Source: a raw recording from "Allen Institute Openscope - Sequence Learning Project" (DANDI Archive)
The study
Head-fixed mice on a running wheel passively watch three 2 s greyscale natural movie clips (A, B, C) while a multi-plane two-photon microscope images four visual cortical areas at two depths each. Training sessions repeat A-B-C for 50 min, then show random order for 20 min. The collection was made to ask whether cortical neurons come to predict a learned sequence, and whether this is common to several areas.

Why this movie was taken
It is one recording of many, not chosen for what it shows. It covers 59.32 s of the random-order part (clips plus grey screen), 50 min into a session, after 500 A-B-C repeats and two earlier training sessions. Awake male mouse 683238, 102 days old, Cux2-CreERT2;Camk2a-tTA;Ai93(TITL-GCaMP6f); posteromedial visual cortex (PM), 277 µm deep. GCaMP6f in upper-layer excitatory neurons brightens when a cell fires. Left: fluorescence, fixed contrast. Right: dF/F against each pixel's median in this clip, 0% black to +59% white; flickering speckle is noise. 142 frames, each averaging 4 raw frames (about 0.42 s), motion-corrected, smoothed; pixels 1.21 µm. Stimuli follow back to back every 2 s; the first full one (A) starts at 0.8 s. Running speed is 0 throughout. Orientation may be rotated or mirrored.

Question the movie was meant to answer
Which cells in this field change in brightness, when, and does this relate to the clip or grey screen being shown?

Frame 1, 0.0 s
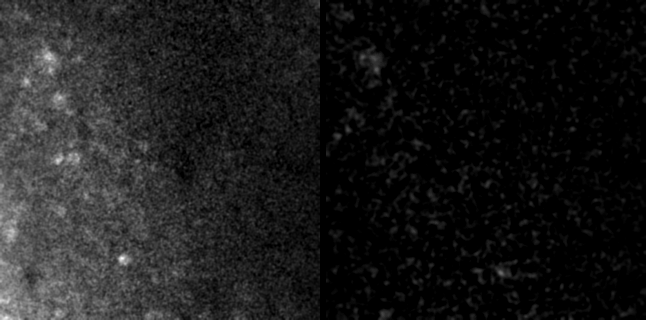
This is a patch of layer 2/3 in PM, a higher visual area that receives input from primary visual cortex. Its excitatory neurons carry GCaMP6f: spikes open voltage-gated calcium channels, calcium binds the sensor, and the cell brightens within tens to hundreds of milliseconds, then fades over roughly a second as calcium is pumped out. Each 0.42 s frame therefore reports recent firing rather than single spikes. Elsewhere, upper-layer pyramidal cells fire sparsely, held in check by local inhibitory neurons that are unlabelled here. After long A-B-C training, random order tests whether cells follow clip content or the expected sequence.

The mouse is sitting still, and most of the population is near its usual level at the tail of the preceding stimulus, before clip A begins. Labelled somata stand out mainly on one side of a diffuse glow, probably from neuropil and out-of-focus cells; the dim side could reflect weaker expression, a shadowing vessel or uneven collection. One bright upper cell and its surroundings sit modestly above their median, suggesting recent firing, as does a small spot on the dimmer side. The compact bright cell lower down shows almost no dF/F, so its brightness is probably resting sensor or calcium load, not a transient.

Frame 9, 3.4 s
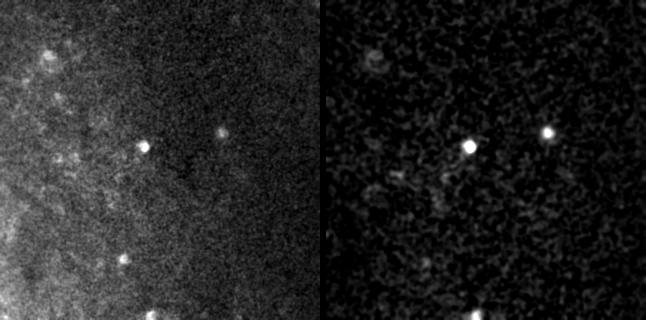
A few cells fire in turn while most stay quiet, the sparse coding expected of upper-layer cortex. The large upper cell peaks at 0.4 s, and a cell at the lower edge is already intense then and stays so at 0.8 s. Both rise before clip A, so A cannot have started them. The upper cell then fades. At 2.1 s a thin process beside it stands out for one frame while its surrounding halo disappears, which fits a brief shift of focus better than renewed firing.

Two silent cells light up in the frame at A's onset (0.8 s): a small upper cell, dark again by 1.3 s, and a cell on the dim side. The dim-side cell rises and falls repeatedly to 3.4 s, past A's end at 2.8 s, so it probably fires in several bouts and not in one response to A. Two central cells rise weakly at 2.9 s; by 3.4 s one is intense, joined by a bottom-edge cell. These could answer clip B, which has just begun, or A's offset; one presentation cannot separate tuning from chance.

The compact lower cell stays steady, supporting a resting signal.

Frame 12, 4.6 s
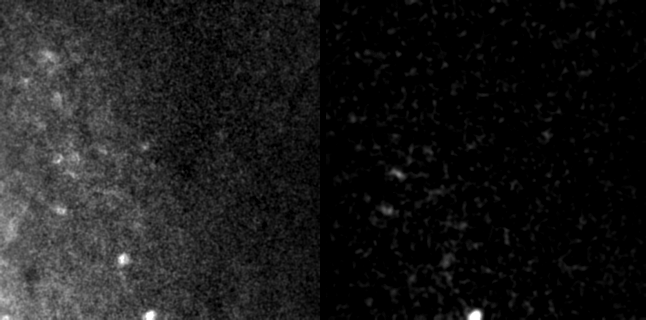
Firing passes to a different small set of cells within clip B (2.8 to 4.8 s). The central cell that was intense at 3.4 s falls steadily and is faint by 4.2 s, as expected if it fired a short burst and then pumped out its calcium. Two cells on the brighter side take over, strong from 3.8 to 4.2 s, when several neighbours also brighten weakly. Such staggered onsets could mean that cells follow different moments of the clip, though spontaneous firing would look similar.

The dim-side cell fades within about 0.8 s, so its earlier brightness at 3.4 s probably reflects some firing after A ended, not only slow sensor decay.

By 4.6 s nearly all transients drop together while the bottom-edge cell stays bright, probably through continued firing. The field also dims at 4.6 s, but unlabelled tissue dims too, probably because less screen light reaches the detector; that change is far too small to account for the falling somata.

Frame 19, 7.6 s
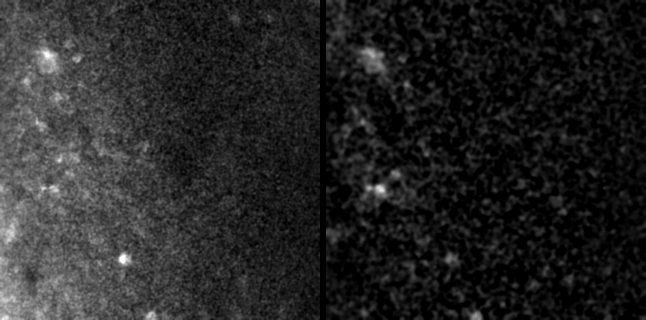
Activity keeps passing between small groups, with little sign of a shared response to stimulus boundaries. The bottom-edge cell stays intense from 3.4 to 6.3 s, spanning most of B and most of the A that follows (4.8 to 6.8 s). About 3 s outlasts the sensor's usual decay after a brief burst, so it probably kept spiking; by 6.7 s it has fallen to about half but is still active.

During this A, a cell at the upper edge of the bright side is active from 5.0 to 5.9 s, and two cells lower on that side stand out at 5.9 s. By 6.7 s all three have faded, while the large upper cell and a compact neighbour are bright. That frame lies at the onset of the next B (6.8 s), so this pair cannot be assigned to either clip.

The neighbour then decays, but the upper cell strengthens again by 7.6 s, when a close central pair and the surrounding neuropil also brighten. The labelled side gains more than twice as much as unlabelled tissue, so screen light explains only part of this and shared drive from B is plausible.

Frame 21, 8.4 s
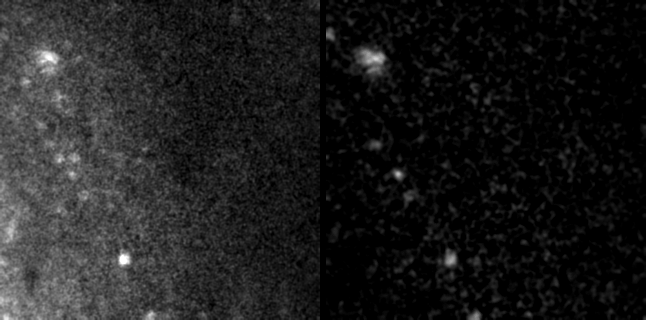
The large upper cell keeps firing through B (6.8 to 8.8 s) while cells in the central group hand over. The upper cell peaks at 8.0 s and is still high at 8.4 s, so its response has been renewed within the clip, probably by further spiking.

The close central pair bright at 7.6 s is quiet by 8.0 s, when a different cell nearby flares and then falls to a faint remnant by 8.4 s, consistent with a brief burst. A small neighbour between them is weak at 7.6 s and brighter at 8.0 to 8.4 s. This same cell fired at 3.8 to 4.2 s, so it has now responded from about 1 s into both presentations of B, the first hint of tuning to a clip moment. The neuropil stays raised from 7.6 to 8.0 s and is back near its usual level by 8.4 s, which fits brief shared drive.

The compact lower cell, slightly raised at 4.6 to 5.5 s, has brightened since 7.2 s and reaches about 28% dF/F at 8.4 s. It stays in place and in focus, so this is probably real firing above a high resting signal.

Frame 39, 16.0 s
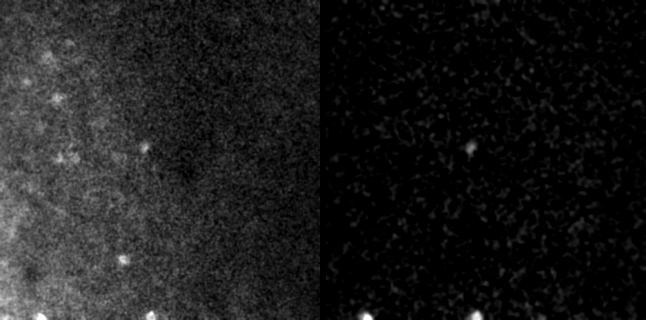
Three A clips run back to back (8.8 to 14.8 s), and two bright-side cells repeat at nearly the same point in them. The large upper cell is weaker by 9.7 s and near its usual level by 10.9 s, ending its long response. A compact cell just below it is silent at 10.5 s, bright at 10.9 s and intense at 11.4 s, then fades by 12.6 s. At 13.0 s it is intense again, until 13.9 s. Both bouts begin in the first frame after an A onset, so early drive from A is likely, although it missed the A at 8.8 s.

A second cell, lower on that side, is active at 10.1, 12.2 and 14.3 to 14.7 s, each time more than 1 s into A. Its weaker activity at 5.9 s fell at the same point, which suggests tuning to a late moment of A. A small cell beside the large upper cell flares once, at 13.9 s.

The bottom-edge cell fires again at 11.8 and 15.6 s, with weaker activity between. Early in clip C (from 14.8 s) the central cell flares at 15.6 s, and another bottom-edge cell is intense by 16.0 s.

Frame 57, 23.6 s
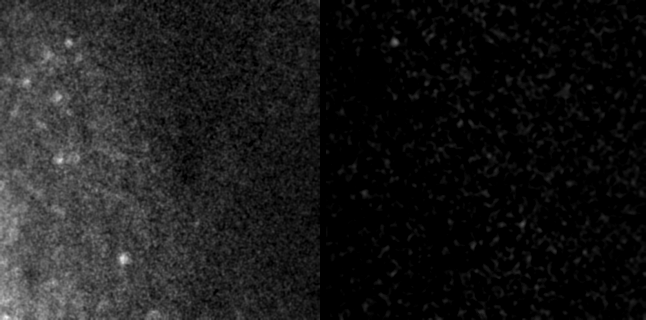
Clip C is shown a second time in a row (16.8 s), and two cells that fired in the first fire again. The central cell, which faded after 15.6 s, is intense at 17.2 to 17.7 s. A bottom-edge cell, bright at 15.6 to 16.0 s, is quiet at 16.8 s and intense at 17.7 to 18.1 s. Separate bouts at similar delays make drive from C plausible. A narrow structure deep in the dim side lights up at 17.2 s and looks broader by 18.5 s, probably a dendrite and soma.

Grey screen follows (18.8 to 20.8 s), and few cells are active: a small neighbour of the compact lower cell at 19.4 to 19.8 s and one at the bright-side edge. When A returns, the compact cell below the large upper cell is intense at once (21.0 s), as in the two previous A clips. A small round cell beside the large upper cell peaks near 21.9 s, and the late-A cell lower down at 22.3 s.

Nearly all have faded by 23.6 s in the next C, as after brief bursts. The central and bottom-edge cells active in the earlier C clips do not fire so far in this one, so their responses are not obligatory.

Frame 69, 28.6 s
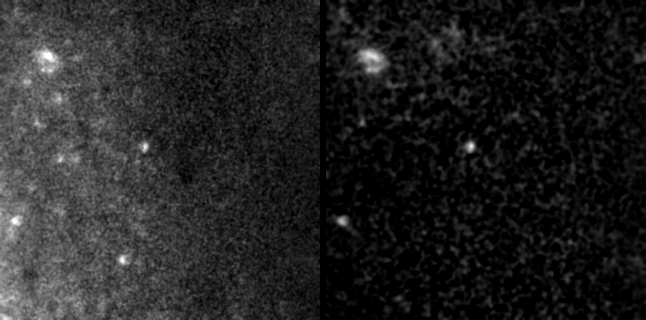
Firing resumes within the same C (22.9 to 24.9 s), so the quiet at 23.6 s was a brief lull and does not show weak drive throughout the clip. A cell near the bottom edge is bright at 24.0 s and already fading at 24.4 s, when another beside it appears and a cell midway down the bright side starts to rise. The midway cell is brightest at 24.8 to 25.2 s, around the switch to A, and faint by 25.7 s, so A did not start its response. A bottom-edge cell fires at 25.7 to 26.1 s.

The early-A compact cell, active in the last three A clips, stays silent here, so it too responds on only some presentations. Variable gain is usual: in V1, neurons fire in sparse, well-timed episodes during a movie, but stochastically [PMC8397750].

Grey screen begins at 26.9 s, and only a few cells brighten weakly. Yet the central cell is intense by 27.8 s and much dimmer by 28.6 s, while the large upper cell and one low on the bright side build up to 28.6 s. With no clip showing, these bursts are probably spontaneous or internally driven.

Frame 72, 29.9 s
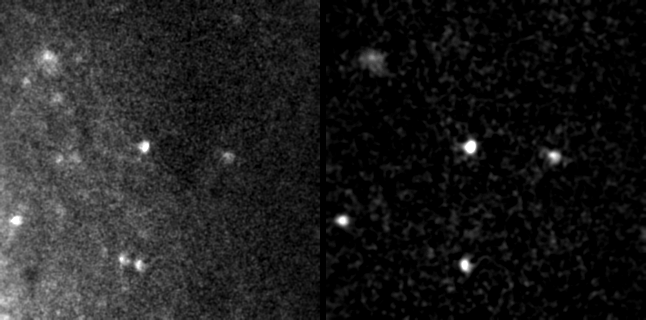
A second grey screen follows the first at 28.9 s, yet firing grows stronger, so these cells do not need a clip to become active. The central cell, still fading from its burst at 27.8 s, fires again and is intense by 29.4 s, staying so at 29.9 s. Such a steep rise needs new calcium entry, so this is a second bout of spiking. A neighbour of the compact lower cell starts by 29.4 s and strengthens, and a dim-side cell joins clearly only at 29.9 s.

These rises begin half a second or more after one blank screen replaces another. Spontaneous network activity is therefore the simplest reading, though a delayed signal about a missing clip cannot be excluded. The neighbour had been quiet until now; the cell active at 19.4 s lies on the compact cell's other side.

The cell low on the bright side was already rising before 28.9 s; it peaks at 29.0 to 29.4 s, then begins to decline. The large upper cell has faded to a diffuse glow, as its calcium is cleared.

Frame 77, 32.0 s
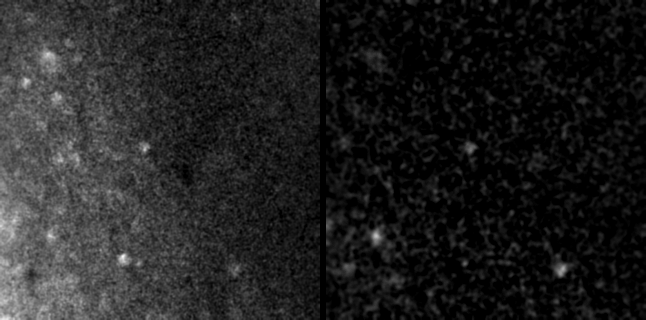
The group recruited during grey screen falls silent one cell at a time. The dim-side cell is already declining by 30.3 s, as after a brief burst. The central cell drops by 30.7 s but keeps a modest glow to 32.0 s, probably from a little continued firing. The neighbour of the compact lower cell stays intense through 30.7 s, then falls after B begins at 30.9 s and is gone by 32.0 s. No clip was driving it, so its firing either ended by chance or was suppressed by the new input; one transition cannot tell.

A small cell on the compact cell's other side, last active at 19.4 s, responds weakly at 30.7 to 31.1 s while the compact cell stays near its resting brightness, so adjacent cells act independently. The large upper cell's glow outlasts its peak by about 2 s, suggesting low-rate firing or out-of-focus processes.

At 31.6 s little but the central cell remains. Two previously quiet cells, one on each side, brighten at 32.0 s, about 1.2 s into B, when the neuropil is also somewhat raised.

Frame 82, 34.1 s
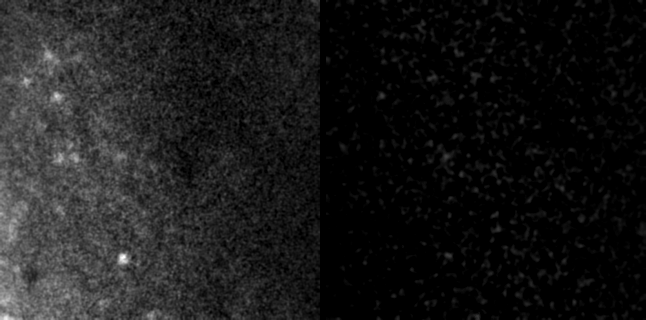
Firing passes from one set of cells to another around the switch from B to A at 32.9 s, and then the population falls almost silent. The cells on either side that were bright at 32.0 s, and the central cell, have largely faded by 32.4 to 32.8 s, as after brief bursts. A bottom-edge cell becomes intense at 32.8 s, too close to the boundary to assign, while a cell near the bright-side edge, already weak before it, builds to 33.2 s. A therefore cannot have started that slower response. The late-A cell below it and a diffuse dim-side cell appear only at 33.2 s, soon after A's onset and earlier in the clip than the late-A cell usually fires.

The compact lower cell brightens modestly from 32.4 s, late in B. Its earlier rises, from 4.6 and 7.2 s, also began during B or at its end, so B may drive it weakly.

By 33.7 s nearly all these responses are gone, and 34.1 s is quieter still. The labelled side dims several times more than unlabelled tissue, so its neuropil activity probably falls too; screen light explains only a small part.

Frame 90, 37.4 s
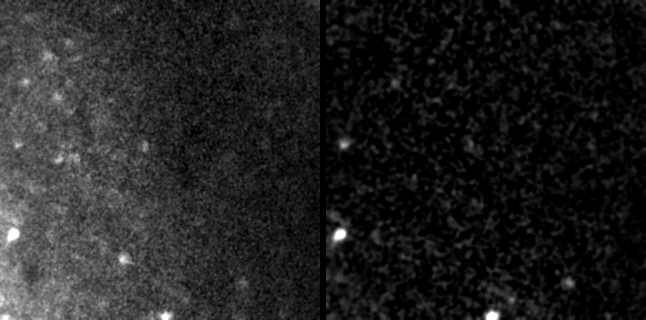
A second A begins at 34.9 s and ends the silence that still held at 34.5 s. At once the bright-side edge cell last seen at 33.2 s flares for one frame, and the small neighbour of the compact cell responds briefly. By 35.3 s a cell near the bottom of the field is intense. It stays bright through 36.2 s, so it probably kept spiking, then is nearly quiet by 37.0 s. Two touching spots low at the bright-side edge, perhaps two cells or parts of one, flare at 35.8 s and have mostly faded by 36.2 s, as after a short burst.

A dim-side cell begins at 35.8 s and peaks near 37.0 s, so the switch to B at 36.9 s did not start its response. A different edge cell is weak at 37.0 s and intense at 37.4 s, joined by the higher edge cell, timing that fits drive from B. A bottom-edge cell is also active at both times. The cells recruited by A and by B differ, as expected if each clip drives its own set. But the early-A and late-A cells stay nearly silent in this A.

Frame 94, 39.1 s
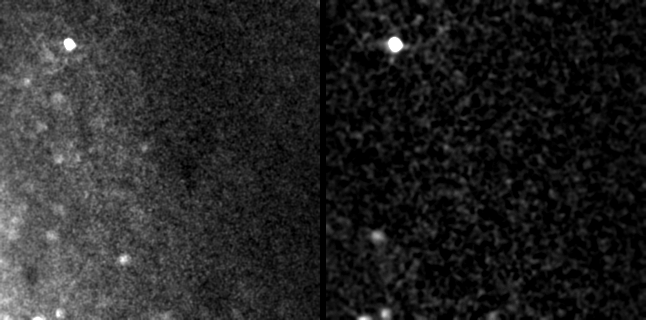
Firing hands over completely from the cells recruited early in B (from 36.9 s) to a few others, ending with a strong burst in the upper group. The central cell, barely raised at 37.4 s, flares at 37.9 s and is gone by 38.3 s, so it probably fired only briefly. The intense bright-side edge cell holds through 37.9 s, then fades by 38.7 s, before C begins at 38.9 s. It therefore followed only part of B, if it was visually driven at all.

At the bottom edge, one cell wanes as another, on the brighter side, becomes intense at 38.3 s and then declines. Such late recruitment fits tuning to a later moment of B, or spontaneous firing.

The small round cell beside the large upper cell, last active at 21.9 s, is already clear at 38.7 s and saturates the display at 39.1 s, so calcium kept entering, probably through repeated spikes. Its onset is too close to the boundary to assign to either clip. The large upper cell itself stays quiet. At 39.1 s the bottom-edge cell that fired in two earlier C clips starts to rise as C begins.

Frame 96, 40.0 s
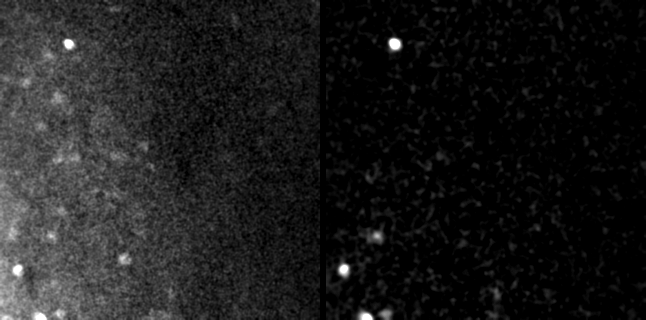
Several cells now fire together within C (from 38.9 s), but their responses differ in length. The small round cell beside the large upper cell stays saturated on the dF/F display through 40.0 s. Clipping hides whether it is rising or falling, but lasting over 0.8 s suggests continued spiking rather than one brief burst.

Low on the bright side, an edge cell that was silent at 39.1 s is intense at 39.5 s and holds to 40.0 s. Its onset, about 0.6 s into C, fits drive from the clip, although the same cell flared at 35.8 s during A. A nearby cell, weakly active at 39.1 s, flares at 39.5 s and drops steeply by 40.0 s, probably after a short burst.

At the bottom edge one cell is intense beside a weaker neighbour. This strong cell fired at 15.6 and 17.7 s, in two earlier C clips, and has been silent or weak outside C, though it missed the C from 22.9 s. It is the clearest sign so far of selectivity for one clip. The field dims at 40.0 s in unlabelled tissue too, probably through screen light, which does not explain these differences.

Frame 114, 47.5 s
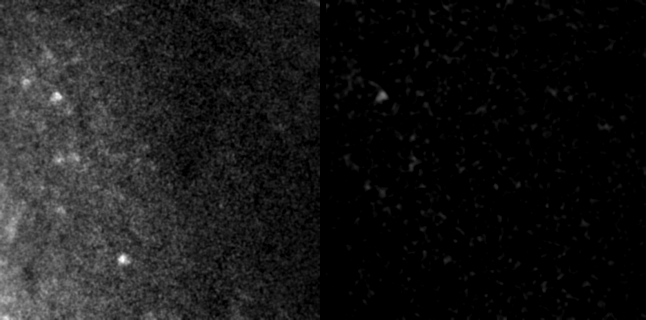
Most activity from C collapses after grey screen begins at 40.9 s, and then cells take turns through grey, two B clips and an A. By 41.2 s the small round upper cell is nearly at its usual level, so its calcium was cleared. The low edge cell keeps a fading remnant, is quiet at 42.5 s, and fires again near 44.2 s.

During grey, the compact cell just below the round one is intense from 41.7 to 42.9 s while the round cell is silent, so the two are driven independently. Lasting over 1 s, this is probably repeated spiking, and no clip is driving it. A cell low on the bright side peaks at 42.9 s, at the end of the grey period.

A cell near the top of the bright side responds modestly at 43.3 and 45.4 s, about 0.4 s into each B, which suggests tuning. A dim-side cell is weakly active at 43.8 s, and two bottom-edge cells at 45.4 to 46.3 s. At 47.1 s, just after A begins, the early-A compact cell fires again and fades by 47.5 s. The field-wide dimming then is mostly screen light, as unlabelled tissue dims too.

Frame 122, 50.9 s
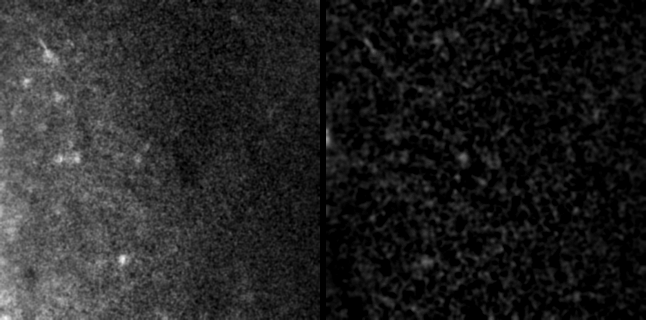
Grey screen from 48.9 to 50.9 s brings the deepest silence so far: no soma rises clearly above noise and the neuropil falls too. Before that, the early-A cell raised at 47.1 s fades by 48.0 s, when two neighbours closer to the bright-side edge brighten modestly, and a third cell is active at 48.4 s. All are quiet by 48.8 s, as expected after a few spikes and calcium clearance. From 49.2 to 50.1 s the neuropil signal runs about 10% below its usual level, while unlabelled tissue changes much less, so the drop reflects less activity across many processes. Loss of clip drive is a natural cause, but cells fired strongly in the grey of 26.9 to 30.9 s, so inhibition or lower arousal may add to it; neither is measured.

At 50.5 to 50.9 s a thin process beside the large upper cell, probably a dendrite, stands out while its soma hardly rises, which fits a slight shift of focus. At 50.9 s, as C begins, the neuropil rises about 6% above its usual level, more than screen light explains, so the clip probably drives the population before any soma clearly fires.

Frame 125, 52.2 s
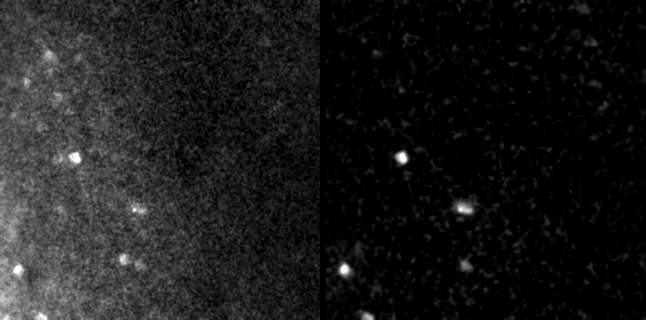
Firing restarts within C, which began at 50.9 s, ending the lull, and several scattered cells are recruited almost together. A neighbour of the compact lower cell responds first, at 51.3 s. By 51.7 s a cell midway down the bright side, one closer to the centre, one low near the bright-side edge and one at the bottom edge have joined. The midway and low edge cells are stronger still at 52.2 s, so calcium entry probably continues, while the early neighbour is already fading, as after a brief burst.

All five were near silent at 50.9 s, so their onsets fall about 0.4 to 0.8 s into C. Two of them, the low edge and bottom-edge cells, also fired together 0.6 s into the C that began at 38.9 s. That repeat makes drive from C likely for this pair, and the bottom-edge cell has now fired in four C clips. For the other three, a spontaneous network event would look similar; the early neighbour's last strong response came in grey screen. The midway cell's close neighbour and the compact cell show no clear response, so recruitment is selective.

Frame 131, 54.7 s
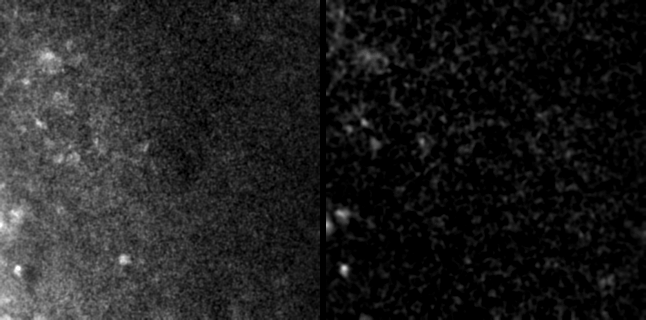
The group recruited together in C breaks up, and its members stop at different times. The midway and more central cells drop steeply by 52.6 s, before grey screen begins at 52.9 s, so the end of the clip did not silence them. They probably fired short bursts, and GCaMP6f fell as calcium was cleared. The bottom-edge cell is also waning by then, again keeping its firing within C.

The low edge cell instead stays intense through 53.4 s and is weaker but still active at 54.7 s. Lasting about 3 s, with nearly 2 s of it in grey, it probably kept spiking with no clip to drive it. Recurrent input or slow intrinsic excitability could sustain this. The shared onset therefore did not impose a shared duration.

The grey screen recruits almost no one for its first second. Then a cell at the extreme bright-side edge starts by 53.9 s and is intense at 54.3 s, and a neighbour joins at 54.7 s, presumably spontaneously. The large upper cell's surroundings and several small spots rise weakly then too, as the processes sharpen, so a focal shift could explain those.

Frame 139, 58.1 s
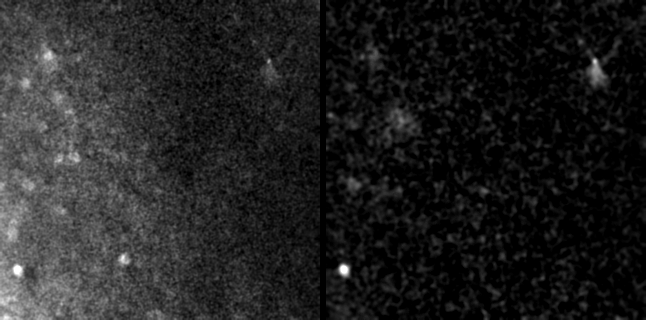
Firing passes through several brief responders during a second grey screen (54.9 to 56.9 s), then C brings back two strongly active cells. At 55.1 s the large upper cell flares while the edge cells active at 54.7 s vanish. Thin processes sharpen at the same moment, so tissue movement probably exaggerates both changes. The neighbour of the compact lower cell that led the group at 51.3 s peaks at 55.5 s and is gone by 56.4 s, as after a short burst; it fires in grey as readily as in C.

The low edge cell, nearly silent from 55.1 to 56.8 s, restarts by 57.2 s and is intense at 57.6 to 58.1 s, showing renewed spiking. This is the third C in a row in which it has fired within about 0.8 s of onset, which makes drive from C likely, though it was silent in the earlier C clips and has fired at other times.

A dim-side cell appears at 56.8 s, at the boundary, weakens at 57.6 s and is strong at 58.1 s. It is the structure that lit up at 17.2 s, also early in C. Its tapered soma and fine branches fit a pyramidal cell filling with calcium.

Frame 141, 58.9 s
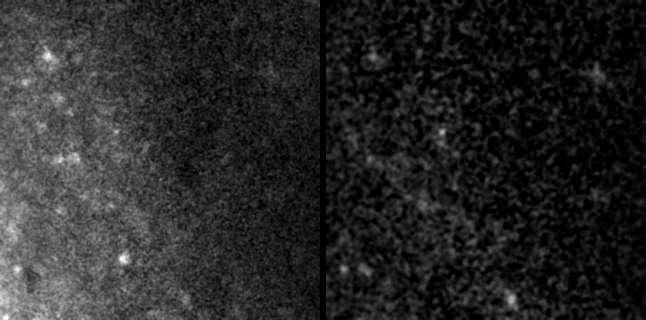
The two strongly active cells fall quiet together late in C while weaker responses appear elsewhere. The low edge cell drops sharply by 58.5 s and is faint by 58.9 s, so its spiking had probably stopped before the boundary and calcium was then cleared. Its bout after the C at 50.9 s instead ran on for about 3 s, far into grey screen. Its onsets in C therefore match in delay but not in duration, as if the clip can start its firing without fixing how long it lasts. The dim-side pyramidal cell fades in parallel, losing its fine branches first, as expected after a brief burst, though it may also be leaving focus.

At the bottom edge, one cell is active at 58.5 s and a different one at 58.9 s, continuing the handover between individual cells. A small central spot and a neighbour of the fading low cell rise weakly at 58.9 s. The neuropil on the labelled side lifts several times more than unlabelled tissue, as a second C begins. Screen light explains only a small part, so this could be early drive from C across many processes.

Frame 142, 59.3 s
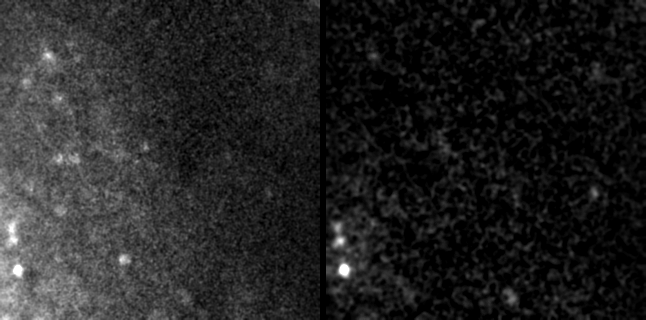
Firing restarts about 0.4 s into the second of two successive C clips, in a tight group at the low bright-side edge. The low edge cell, still fading from its bout at 57.6 to 58.1 s, saturates the dF/F display again, while the weak spot beside it has disappeared. Such a steep rise within one frame suggests a strong burst of spikes and rapid calcium entry. This is the fourth C in a row in which this cell has fired soon after onset (39.5, 51.7, 57.2 and now 59.3 s), which makes chance less likely. It did not fire in the three C clips before 25 s, so its response either varies in gain or emerged during the recording. Two cells, or parts of one, just above it brighten as well, one of them the edge cell that fired early in B at 37.4 s.

The central spot and neuropil lift fade quickly. The bottom-edge cell wanes, and a small dim-side spot rises weakly. The bottom-edge cell selective for C is not yet clearly active, but the recording ends before the point at which it usually fires.

